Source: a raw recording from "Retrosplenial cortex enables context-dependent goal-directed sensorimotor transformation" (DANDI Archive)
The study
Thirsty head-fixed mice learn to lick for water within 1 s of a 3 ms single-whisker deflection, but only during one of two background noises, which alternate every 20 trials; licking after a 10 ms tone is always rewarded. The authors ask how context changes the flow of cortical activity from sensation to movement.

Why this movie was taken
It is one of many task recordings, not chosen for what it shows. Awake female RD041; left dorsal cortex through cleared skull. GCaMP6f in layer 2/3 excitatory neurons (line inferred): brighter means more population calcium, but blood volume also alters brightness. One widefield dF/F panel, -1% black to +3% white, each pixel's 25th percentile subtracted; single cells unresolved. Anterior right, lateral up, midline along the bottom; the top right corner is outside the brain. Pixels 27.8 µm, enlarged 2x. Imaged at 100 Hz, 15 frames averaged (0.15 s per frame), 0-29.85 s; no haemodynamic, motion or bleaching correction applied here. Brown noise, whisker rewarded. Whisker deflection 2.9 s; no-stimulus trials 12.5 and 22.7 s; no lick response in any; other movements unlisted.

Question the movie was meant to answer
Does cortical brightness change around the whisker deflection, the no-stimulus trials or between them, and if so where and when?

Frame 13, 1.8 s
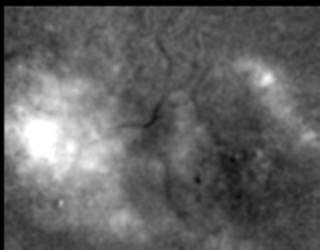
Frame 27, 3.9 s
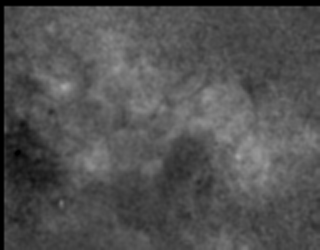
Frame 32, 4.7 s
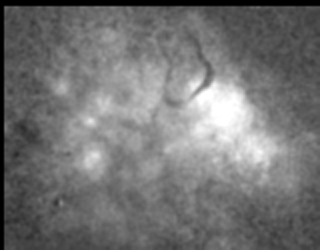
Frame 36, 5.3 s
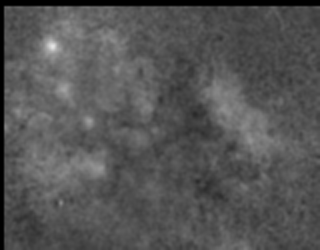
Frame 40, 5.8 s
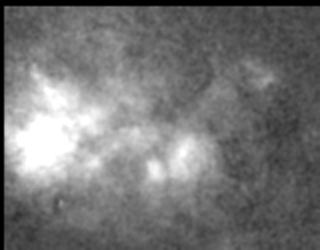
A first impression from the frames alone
The limb-visual-anterolateral event recurs on a nearly regular clock of about 3.5 s, then misses a beat. Seen, using the event times in the notes: about 2.9, 5.8, 9.5, 13.2, 16.7, 20.4 and 23.8 s. The intervals are 2.9, 3.7, 3.7, 3.5, 3.7 and 3.4 s. Limb patches lighting just after edge flicker at 0.3 s may be an earlier partial member. The next beat, expected near 27.3 s, is absent and a broad low state appears instead. The notes call this event recurring but not regular. Inference: an infraslow motor or arousal rhythm, such as posture adjustment, forelimb movement or a sigh, could pace the whole dorsal cortex. Three cycles also roughly match the 9.6 and 10.2 s spacing of these trials, so events fall 0, 0.7 and 1.1 s from each trial and could mimic a weak trial response. The sample is seven events picked by eye.

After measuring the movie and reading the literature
Movement-linked cortical events, evenly spaced for 21 seconds
In one 30-second recording of a waking mouse, a movement-like flicker at the image edge accompanied a brightening of limb, probable visual and far-side frontal cortex that came seven times about 3.5 seconds apart, but two earlier events broke the pattern and none of five other clips repeated it, so a true clock is unproven.

The decisive tests, detection across the whole session and alignment to body, face and breathing records, could not be run; this clip is 3000 of 109199 raw frames. A search control that could be run weakens the clock: runs as even as this one also turn up in some other clips when every small block is tested.

The events themselves are real. While the mouse sat through three trials without a lick response, a compact anterolateral spot brightened by 1.2-1.9% dF/F in about 0.3 s and faded over about a second. A limb peak and a posterior, probably visual, peak lay within 0.45 s of 9 of 9 events, each more often than chance (p 0.03), while tongue/jaw cortex did not. Area names are inferred from approximate atlas positions.

Seven of nine events, from 2.8 to 23.8 s, are 3.0-3.7 s apart. Two earlier ones at 0.28 and 1.68 s are not, and the reader omitted the second. Simulated random events rarely give so even a run (at most 0.015%), and the autocorrelation peaks at 3.6 s (0.40, p 0.002), but neither value allows for having noticed the run first. The beat near 27.3 s is missing.

A flicker outside the brain accompanies 8 of 9 events (p 0.016). A pattern learned from two flickers recurs at 0.15, 13.1, 16.5, 20.3 and 23.7 s, but misses 9.45 s; edge peaks alone are irregular, so the edge links events to movement and does not prove a clock. The spot outlasts the flicker, so displacement alone is unlikely; motion and blood were not corrected. Averaging to 0.15 s blurs order, and percentile subtraction, a constant per pixel, cannot create the spacing. Taking a 30 s excerpt could.

The best reading is repeated small movements with their usual cortical calcium, not licking. Cause, direction and pacemaker are untested. 'Paces the whole dorsal cortex' is not supported, since tongue/jaw cortex does not join. In 0 of 5 other clips, including one from this mouse, was there such a train. The first regular beat coincides with the whisker deflection, others follow the no-stimulus times by 0.59 and 1.01 s; three trials cannot test locking.

Passages read in the source paper do not treat this. The nearest opened paper, on fidgets with visual-cortex activity (PMC9512619), covers the kind of event; only the spacing and the three-region map in one clip remain new.

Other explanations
1. Regularity is a chance run noticed afterwards, about 50% for the spacing (not for the events). For: two early events break it, similar runs found by search in other clips, no repeat. Against: simple-null p at most 0.00015 and large, well separated events.
2. True session-wide internal rhythm, about 8%. For: six intervals of 3.0-3.7 s. Against: as above, and 27.3 s lapse.
3. External periodic stimulus, about 5%. For: near-even spacing and a probable visual patch. Against: jitter SD 0.25 s, lapse, edge movement, mean map darkens near auditory cortex (by eye). The paper says noise is continuous.
4. Motion or blood artefact alone, about 10%. For: no correction, vessel outlines change at event frames. Against: slow decay after brief flicker, compact repeated patches.
5. Trial response, about 2%. For: 2.79 s half-rise is within a frame of the deflection (2.9 s). Against: events follow the no-stimulus times by 0.59 and 1.01 s. Three trials cannot test locking.
6. Cortex leads and movement follows, about 5%: direction unresolved.

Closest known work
PMC9512619 (nearest; opened in passages): spontaneous stereotyped startle-like fidgets in head-fixed mice, with 47% of visual cortical neurons co-active. Same: spontaneous stereotyped movement with visual-cortex calcium. Differs: two-photon local fields with body video; passages read give no regular interval. Left as new: only the 3.5 s spacing of seven events and the joint limb-posterior-anterolateral map, in one clip.
PMC8802326 (opened in passages): fidgeting, blinking, sighing and swallowing drive brain signals; no 3.5 s rhythm in passages read.
PMC6800083 (could not be opened): a title-level lead.
PMC11136495 (not opened; abstract opening): pan-cortical imaging related to spontaneous behaviour.
PMC13313688 (source, opened in passages): considers uninstructed movement, not this rhythm.

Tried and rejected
Whole-map detection in place of the local spot: adds 15.75 and 27.0 s, misses 3.0 s. Template with shifts and block-by-block run search across clips: run, and weakened the clock claim. Moving-window search for any compact spot: noisy peaks in other clips. Auditory or noise-loop pacing, licking and trial locking: poorly supported. Literature searches on periodic movement, infraslow rhythms, fidgets, blinks and cascades gave no closer match; the sigh/swallow search could not run.

